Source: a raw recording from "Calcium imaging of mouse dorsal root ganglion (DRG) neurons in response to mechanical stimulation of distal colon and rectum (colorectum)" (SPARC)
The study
The authors image mouse dorsal root ganglia (DRG, T12 to S1) ex vivo, still connected to the colorectum, in warm Krebs solution, to characterise how colorectal afferents respond to mechanical and chemical stimuli and where their cell bodies lie. VGLUT2-Cre mice crossed with Ai95D express GCaMP6f (brighter when calcium rises) in VGLUT2 sensory neurons.

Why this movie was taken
It is one of many recordings made to find neurons responding to colorectal stimulation; it was not selected for its content and may be uneventful. L5 DRG, female mouse 20200702, 29.9 weeks, saline group. The stimulus, read from the file name, is probably graded distension (steps from 15 to 60 mmHg); onset times are not recorded. Only a small share of a ganglion's neurons serve the colon. Widefield, 175 frames (one in 12 of 2100 kept, so brief events can be missed), no time stamps; complete recordings of this series last about 30 to 35 s. Scale unknown. Top: fluorescence as deposited, reduced. Bottom: same field, aligned, rise over baseline relative to surroundings (black none, white 4%), lightly smoothed; it hides field-wide changes, and movement, focus shifts or debris can light it up. Rings or crescents appearing with tissue shifts are probably dust.

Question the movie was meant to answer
Do any neurons in this ganglion change fluorescence during the recording, and if so, which, when and for how long?

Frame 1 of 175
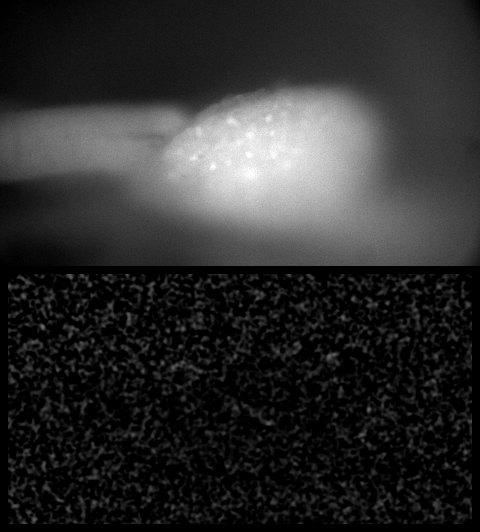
The ganglion houses the cell bodies of sensory neurons whose axons run out to peripheral targets and in to the spinal cord; here it is the swollen body joined to a cable of axons, either the spinal nerve or the dorsal root. Most of an L5 ganglion serves the hindlimb and skin: in a similar preparation only 7 of 791 colorectal afferents lay in L5, all of them high-threshold cells answering from 30 mmHg (PMC6513768). When distension stretches the gut wall, mechanically gated channels in their endings depolarise the terminal and spikes travel up the axon. Spikes that invade the soma open voltage-gated calcium channels, and GCaMP6f brightens within tens of milliseconds; in DRG somata it returns to baseline over 1 to 2 seconds (PMC6513768). A soma responding to graded pressure should therefore give repeated transients, or a raised plateau when it fires fast.

At this moment the neurons show no clear response. A few dozen somata stand out on the ganglion's surface near the axon bundle, probably because they hold more indicator, have higher resting calcium or lie in focus. The rise-over-baseline map is mostly strong grain, with a faint slanted streak among these somata and a small smudge at the ganglion's blurred upper edge; neither is yet distinct enough to call a cell. The far side of the ganglion is out of focus, where a responding neuron could go undetected.

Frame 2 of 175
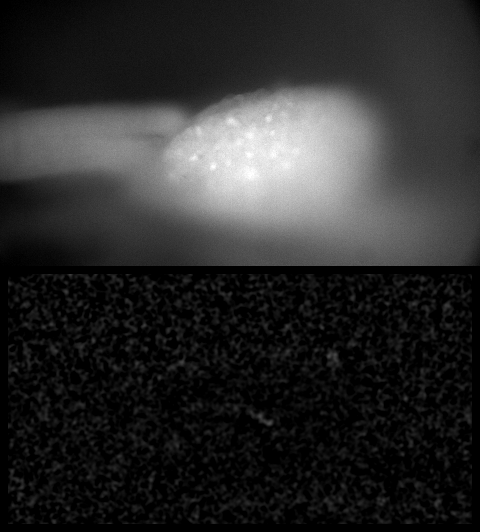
The neurons still show no clear calcium response: the same somata near the axon bundle keep their brightness, and none lights up as a discrete, rounded spot in the rise-over-baseline map. The colorectal afferents among them, if any are in view, are therefore either not yet stimulated, below their pressure threshold, or firing too little to raise somatic calcium detectably.

As the grain fades, two weak patches stand out more plainly: the oblique streak among the in-focus somata and the smudge near the ganglion's blurred upper edge. Both were already there in the previous frame, so neither marks an onset. The streak is about three cell widths long and runs beside a bright soma rather than filling it, so a slight tissue shift, or dust over a bright cell border, is likelier than firing. The smudge is more compact, so an out-of-focus cell whose calcium was already raised when recording began remains possible there. A neuron responding to distension should grow brighter at a fixed, cell-shaped position.

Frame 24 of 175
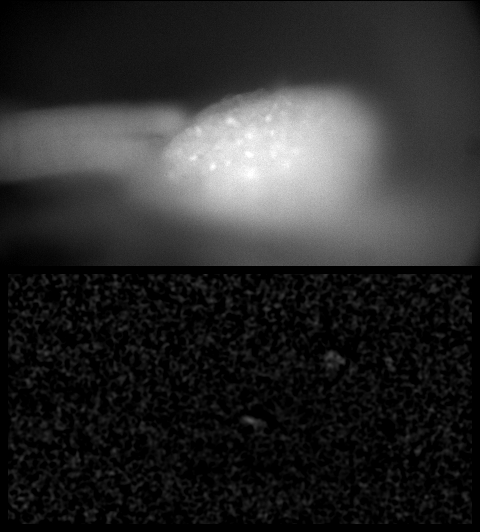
The ganglion's in-focus neurons still give no convincing calcium response over this interval, roughly four seconds if the recording has the usual length. The somata keep their relative brightness, so the L5 cells in view show no sign of recruitment by distension yet, whether because pressure has not risen or because few or none of them serve the colon.

The streak does not behave like a neuron. It sinks into the grain, returns as a thin line about five cell widths long beside a bright soma, vanishes, then appears for two kept frames as a shorter patch on that soma, just as the whole field shifts slightly. One signal that changes shape and site fits movement of a bright border, or dust over it, better than a cell's calcium. The final patch does lie on the soma, making that cell worth following.

The smudge at the ganglion's upper edge behaves differently: it stays lit in place throughout, varying but never lost. It could be an out-of-focus neuron with raised calcium or an optical feature at a steep tissue edge; already on at the start, it shows no onset that distension could explain.

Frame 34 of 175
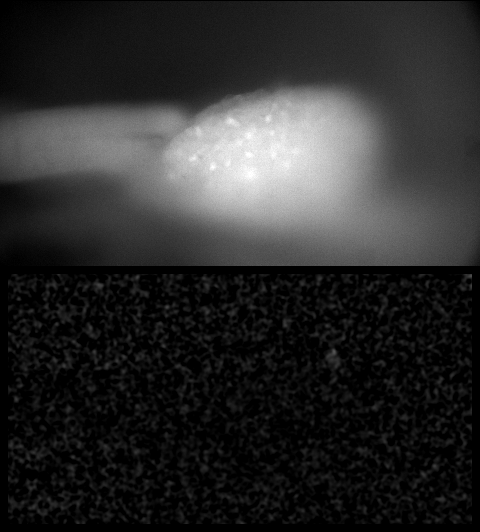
The ganglion's neurons show no new calcium response over this interval, probably about two seconds. The soma I suggested following does not build on its faint signal: the patch on it is gone two kept frames later, a weak arc returns beside the cell rather than on it, lasts some six kept frames, and is absent now. Vanishing within about 0.4 seconds is fast for a DRG soma, where GCaMP6f takes 1 to 2 seconds to return to baseline after a spike (PMC6513768), and the changing site and outline favour slight movement of a bright cell edge.

The smudge at the ganglion's upper edge persists in place at nearly unchanged strength, even when the streak vanishes, so the two sites have separate causes. Because the smudge was there from the start and lies over blurred tissue, it gives no evidence of a stimulus-driven onset. A deeper cell with steadily raised calcium would look like this, but so would a fixed optical feature at the tissue edge.

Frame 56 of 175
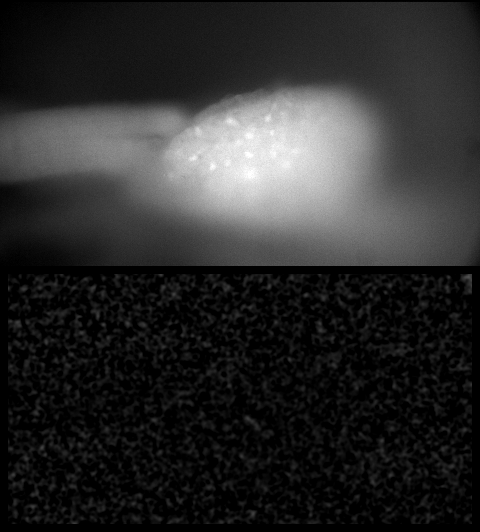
The ganglion's in-focus somata stay without a convincing calcium response over this stretch, probably about four seconds; they keep their places and relative brightness, and no new cell-shaped signal appears. About a third of the recording has passed, so either pressure has not yet reached the threshold of any colorectal afferent in view, or few such cells are in focus. The streak beside the soma I have been following comes and goes three times, each for two to five kept frames, and is faint now, with no build-up from one appearance to the next.

The change worth noting is at the ganglion's upper edge. The smudge, lit in place for about ten seconds, weakens by about a third midway, recovers, and then falls to roughly half within the last three kept frames. A deep neuron that stopped firing would fade at about this pace. However, the whole field shifts in the same few frames and a patch lights at the far corner of the map, so a movement artefact at the steep tissue edge cannot be separated from calcium clearing in an out-of-focus cell.

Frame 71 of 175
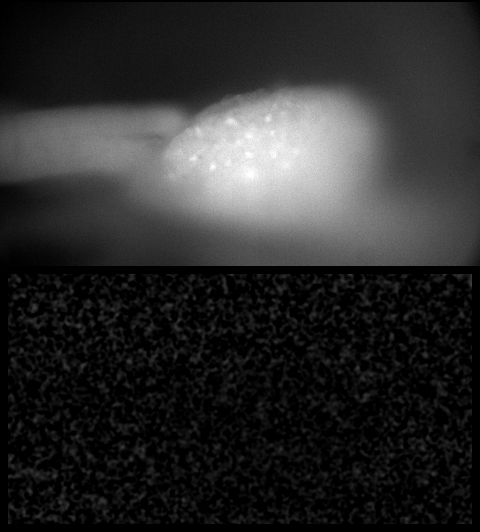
The ganglion's in-focus neurons remain quiet over this interval, probably about three seconds: no soma rises above baseline as a discrete spot, and the map's grain reshuffles from frame to frame. The streak at the soma I have been following is gone after the first frames and does not return, so it did not build toward a response as graded distension would predict.

The smudge at the ganglion's upper edge finishes its fall within a few kept frames and stays off, an overall decline of about one second after some ten seconds lit. That pace would suit calcium clearing from an out-of-focus cell, but the decline began as the field shifted, and nothing shows that the site is a neuron. If it was one, it was active from the start and went quiet, the opposite of recruitment by rising pressure. At about 40% of the recording, silence in the focused layer fits either pressure below threshold or no colonic afferents there.

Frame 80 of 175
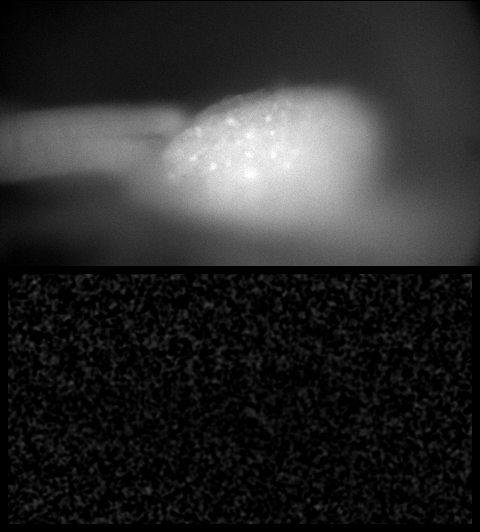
The ganglion's neurons stay quiet over this interval, probably a little under two seconds: no soma rises above baseline as a discrete, lasting spot, and the map's grain keeps reshuffling. Any colorectal afferents in the focused layer are still not firing enough to raise somatic calcium detectably. The smudge at the upper edge has not come back.

The tissue itself shifts slightly in the latest frame, by a fraction of a soma's width, without a measurable change in the sharpness of the cells. With that shift a trace of the oblique streak beside the soma I have been following is just visible again, barely above the grain. Its return at the moment of movement fits displacement of a bright border better than renewed firing, which should fill a rounded soma and take a second or more to fade. One faint frame cannot exclude very weak activity, but it does not count as a response.

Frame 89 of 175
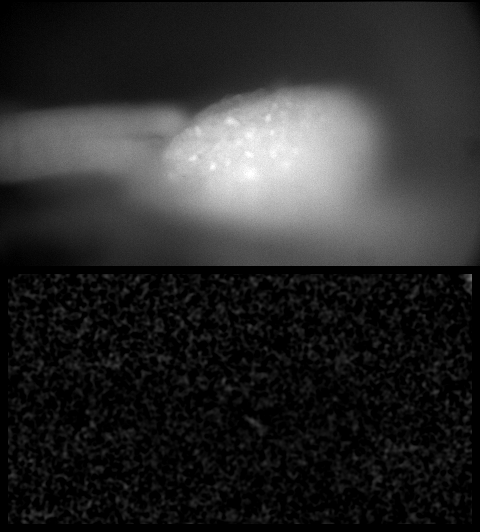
The ganglion's neurons still show no convincing calcium response at about the halfway point, probably some two seconds further on. The only recurring signal is the oblique streak at the soma I have been following: it is faint at first, lost for a few frames, then returns over the last four kept frames and is somewhat clearer now than in the previous note. Its brightest point now lies on the cell body, but a firing soma would be expected to brighten as a rounded cell, and this signal stays narrow with a slanted tail.

The whole field shifts again as the streak returns, and the bright patch at the extreme corner of the map, away from the ganglion, comes back with that shift, as it did at an earlier one. The cells keep their sharpness. Movement of a bright cell edge therefore remains the best explanation. Because the streak has lasted a few frames, weak firing is not fully excluded; a signal that rounded up and outlasted the shift would change my reading.

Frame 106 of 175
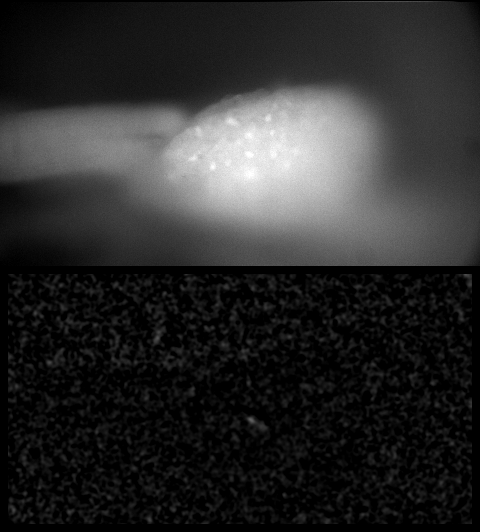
The neurons remain without a convincing response, but the soma I have been following gives its clearest signal so far. Its streak is lost for the first part of this interval, probably about three seconds, returns faintly, then stays on for the last six or seven kept frames and is strongest now, on the cell body with a slanted tail. That rise could be slow calcium build-up as an afferent starts firing. However, it reaches only about 1% above baseline, is narrow rather than round, and extends well past the cell. In another recording of this same ganglion, a responding neuron rises about twice as high and fills a rounded soma. Movement at this bright cell's border, or dust over it, therefore remains likelier. A soma that rounded up and held or stepped higher would favour firing.

A second faint spot appears in the last third of the interval, but it lies in the bath beyond the axon bundle and moves quickly along it toward the ganglion. It is therefore probably a particle carried in the Krebs solution, not a neuron.

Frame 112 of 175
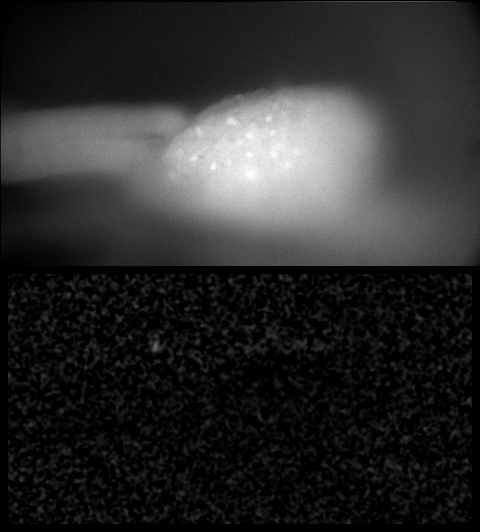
The soma I have been following did not go on to a sustained response: its signal weakens by the next kept frame, is lost in the grain one frame later and stays absent, within an interval of probably about one second. Even a short burst should have left a slower tail, because GCaMP6f in DRG somata takes 1 to 2 seconds to return to baseline (PMC6513768). Soon after the streak goes, a faint band appears along the ganglion's upper edge with a darker zone inside it, then weakens. Paired brightening and darkening along the tissue border is what a small shift of the whole ganglion would produce, and it explains both sites better than firing.

The spot in the bath is now the clearest signal, but it lies outside the ganglion, changes outline and drifts slowly toward the axon bundle. That still fits a particle in the Krebs solution. No in-focus soma has yet shown a convincing response.

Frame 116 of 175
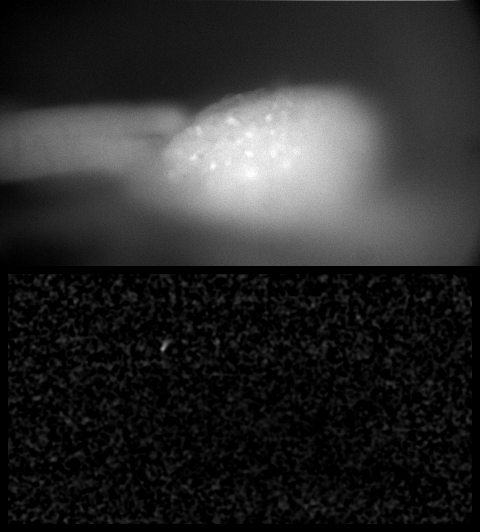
The ganglion's neurons stay quiet over this interval, probably a little under one second. The in-focus somata keep their places and relative brightness, and the soma I have been following shows no return of its streak above the grain. Any colonic afferent in the focused layer is therefore still not firing enough to raise somatic calcium detectably.

The only clear signal remains outside the ganglion, in the bath beside the axon bundle. It jumps toward the ganglion by less than a soma's width in the first kept frame, then nearly stalls, while changing from a diffuse patch into a brighter, narrow curved sliver, which fits a particle in the Krebs solution turning or coming into focus. A firing soma would brighten in place and keep its outline. This step runs mainly alongside the bundle. If the particle crosses the ganglion, a bright spot there could be mistaken for a response. A much fainter spot just off the ganglion's edge also lies in the bath, and one frame cannot separate it from grain.

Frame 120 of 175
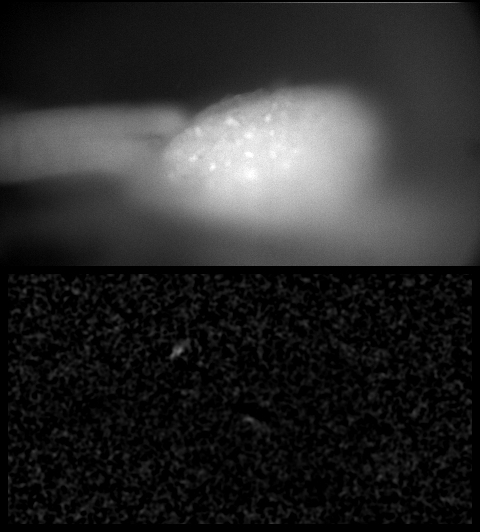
The ganglion's neurons still show no convincing calcium response over this interval, probably a little under one second. For two kept frames after the previous note, nothing cell-sized rises among the somata. Then a thin slanted arc emerges, barely visible in one frame and clearer now, its brightest point on the soma I have been following.

A recruited afferent should brighten across its rounded cell body. This signal is instead a narrow edge, about three cell widths long, with a darker band directly alongside it, a bright-dark pairing expected when a bright border moves. The whole field shifts slightly in this same frame, so tissue movement remains likelier than firing, although the arc is too new to exclude a weak onset.

The particle in the bath drifts on alongside the axon bundle toward the ganglion, spreading from a sharp sliver into a broader patch as it turns or changes focus. It has not yet reached the somata.

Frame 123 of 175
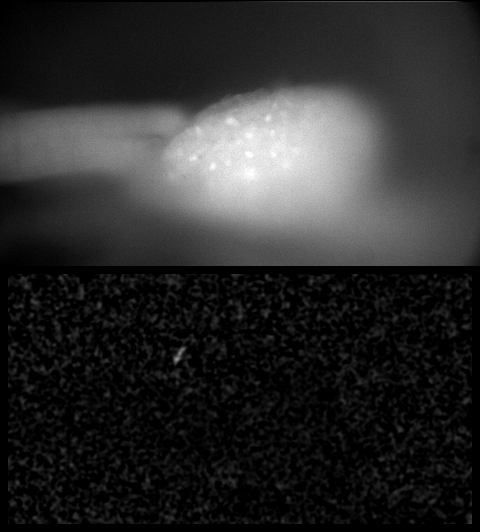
The soma under the new arc does not go on to a sustained response. The signal shrinks to a trace by the next kept frame and is then lost in the grain, all within probably about half a second. That is too fast for calcium: after even one spike, GCaMP6f in DRG somata needs 1 to 2 seconds to return to baseline (PMC6513768). The arc came and went with a small shift of the field, so displacement of the bright cell border remains the better explanation for that narrow edge. No other soma rises above the grain.

The particle in the bath has slowed and edges toward the notch where the axon bundle meets the ganglion, without reaching the somata. It narrows from a patch into a slanted sliver while staying bright, which fits turning in the Krebs solution or refocusing. Changing shape out in the bath, it gives no evidence of neuronal firing.

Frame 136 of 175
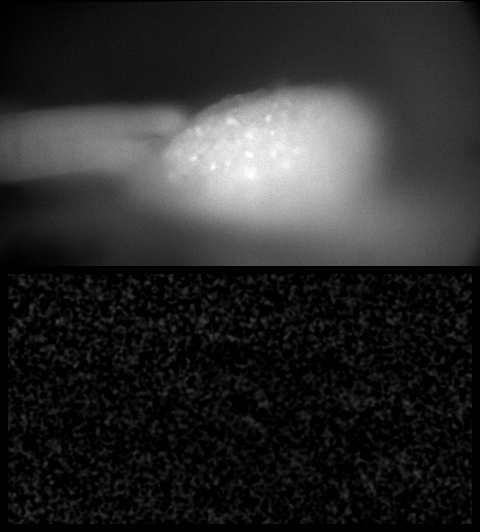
The ganglion's neurons still show no sustained response over this interval, probably about two and a half seconds. The soma I have been following gives only brief slanted arcs: a speck early on, a clearer arc about two-thirds of the way through that lasts three kept frames, and a weaker one just above the grain now. The clearer arc peaks on the cell body but is narrow, stays below 1% and disappears within about half a second. A firing afferent would be expected to fill its rounded soma and fade over a second or more, so movement of a bright border, or dust over it, remains likelier.

The particle in the Krebs solution speeds up into the notch where the axon bundle meets the ganglion, broadens into a dimmer patch and vanishes there. It has probably left focus or lost contrast against the bright tissue. The clearer arc appears well inside the ganglion just after the particle fades, so the particle does not readily explain it.

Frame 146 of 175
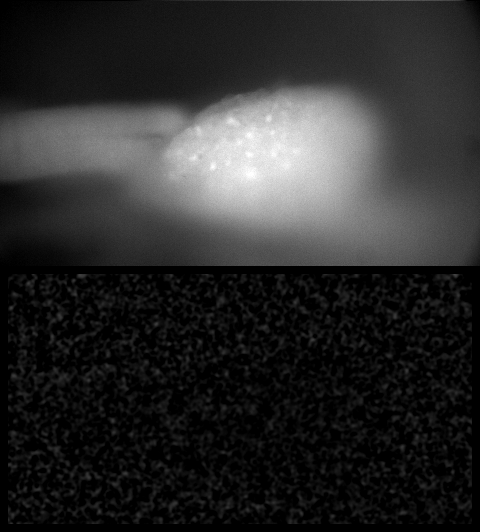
The ganglion's neurons stay quiet over this interval, probably a little under two seconds. The soma I have been following keeps the trace of its last arc for a kept frame or two, then loses it, and neither it nor any neighbour rises above the grain afterwards, so that arc did not lead into firing. With more than four-fifths of the recording gone, no afferent in the focused layer has shown the repeated, held or stepwise calcium rise that graded distension would be expected to produce.

A faint band emerges along the axon bundle's upper edge at the end of the interval, above the usual grain. It follows the tissue border rather than any strand of axons, and it appears as the whole field shifts slightly, so it marks displacement of the bundle's edge and does not count as axonal activity. The somata themselves show no lasting change in sharpness or brightness.

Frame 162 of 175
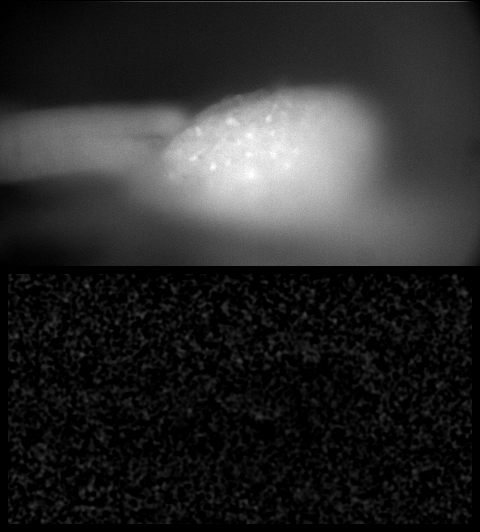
The ganglion's neurons stay quiet over this interval, probably about three seconds. One faint patch rises among the bright somata about a third of the way through. It is larger and less slanted than the earlier streak and lies about one cell width from the soma I have been following, rather than on it. It lasts three kept frames, about half a second, and stays below 1%. A spike in a DRG soma should fade over 1 to 2 seconds (PMC6513768), and the patch is wider than one cell, so it does not count as a response, though a weak transient in a blurred neighbour cannot be excluded. Now only a weak smear, hardly above the grain, lies near the same place.

The band along the axon bundle's upper edge holds for about two seconds, then fades after the field shifts again, as expected of a displaced tissue border. With over 90% of the recording gone, any colonic afferents in the focused layer have shown no sustained or stepwise recruitment; deeper, blurred cells remain poorly tested.

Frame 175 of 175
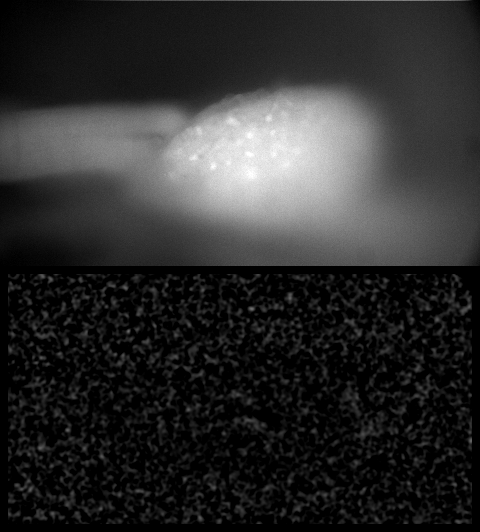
The ganglion's neurons end the recording without a convincing calcium response. The soma I have been following does brighten once more, as a compact spot on the cell body in two kept frames shortly before the end. This is its most cell-like appearance, but it stays below 1%, fades within about half a second, and comes one frame after the whole field shifts, when a separate crescent also lights at the ganglion's far side. Movement therefore remains likelier than firing. The weak smear there in the last frame barely exceeds the grain, which strengthens across the bath as well as the tissue and is noise rather than a shared neuronal response. Faint patches over the ganglion's blurred far side late on have no cell outline.

Across the recording, then, no in-focus neuron shows the repeated, held or stepwise rise expected of a distension afferent. The only lasting signal was the blurred smudge at the ganglion's upper edge, on from the start and off after about ten seconds. Probably few or no colonic afferents lie in the focused layer, or the stimulus did not reach their threshold; without its timing I cannot separate these.

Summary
Colorectal afferents turn gut-wall stretch into spikes. When spikes invade the soma in the ganglion, calcium enters and GCaMP6f brightens, returning to baseline over 1 to 2 seconds (PMC6513768). Graded distension should therefore produce repeated transients, or held and stepwise rises, in the few L5 neurons that serve the colon. In a similar preparation these were only 7 of 791 colorectal afferents, all needing 30 mmHg or more (PMC6513768).

Here, a few dozen somata near the axon bundle kept their relative brightness throughout (probably 30 to 35 s), and none showed such a response. A smudge at the ganglion's blurred upper edge was lit from the start, fell over about one second around frames 54 to 58 (about 10 s) and stayed off. A weak slanted streak recurred beside or on one bright soma: as a long line beside it up to about frame 41, then mostly on it, most clearly at frames 101 to 107 (about 20 s), with brief arcs at frames 120 and 131 to 133. It was narrow, about 1% at most, and several appearances came with small shifts of the field. A spot drifting through the bath from about frame 99 and vanishing at the ganglion's notch by frame 130 was probably a particle in the Krebs solution.

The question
No in-focus neuron showed a convincing fluorescence response. Two sites changed. The upper-edge smudge is the only lasting one: about ten seconds on, then off. It could be an out-of-focus neuron falling silent, but its fall began as the field shifted and it has no clear cell outline, so it is unresolved. The soma with the streak brightened by 1% or less for a few kept frames at a time, including a compact spot at frames 172 to 173; most appearances ended faster than a DRG soma's calcium should clear. A wider patch beside it at frames 151 to 153 was equally brief.

For comparison, a responding neuron in another recording of this ganglion was round, rose about 2% and stayed up for most of 13 kept frames, and responders in an L6 ganglion were stronger and longer. Nothing like that appears in the focused layer here.

The movie answers the question partly. It argues against clear responses in the focused layer. A spike's transient should span several kept frames, so mainly dim transients, shared slow changes and blurred far-side neurons are untested. Without stimulus times, silence cannot be assigned to subthreshold pressure or to absence of colonic afferents.

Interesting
1. One bright soma carries a recurring streak. It could be firing weakly, or its bright border, or dust over it, could exaggerate movement. I favour the optical cause: the signal lies beside the cell early on, and the same paired slanted bands appear at this place in a recording of this ganglion at another focus. A repeat response of one neuron could also recur, so the recurrence alone does not settle it. Motion-corrected traces from all 2100 frames, with a calcium-insensitive red marker, would separate them; axonal block with tetrodotoxin would test for spikes arriving from the colon.

2. The tissue shifts repeatedly by a fraction of a soma's width (for example near frames 55, 80, 120 and 171), while the cells stay about equally sharp. Distension steps might tug the attached nerve, or perfusion might move the ganglion. Muscle contraction is less likely if the bath contained nifedipine, as in a published version of this preparation (PMC6513768). The motion is fairly certain; its cause is a guess. Recording pressure and displacement together, or stopping flow, would test it.

3. The upper-edge smudge behaves like a cell that was active at the start and then went quiet, the reverse of recruitment by rising pressure. Ongoing activity in a deep neuron and an optical feature at a steep tissue edge both fit, and I cannot choose between them. Refocusing on that edge and recording before, during and after distension would distinguish them.

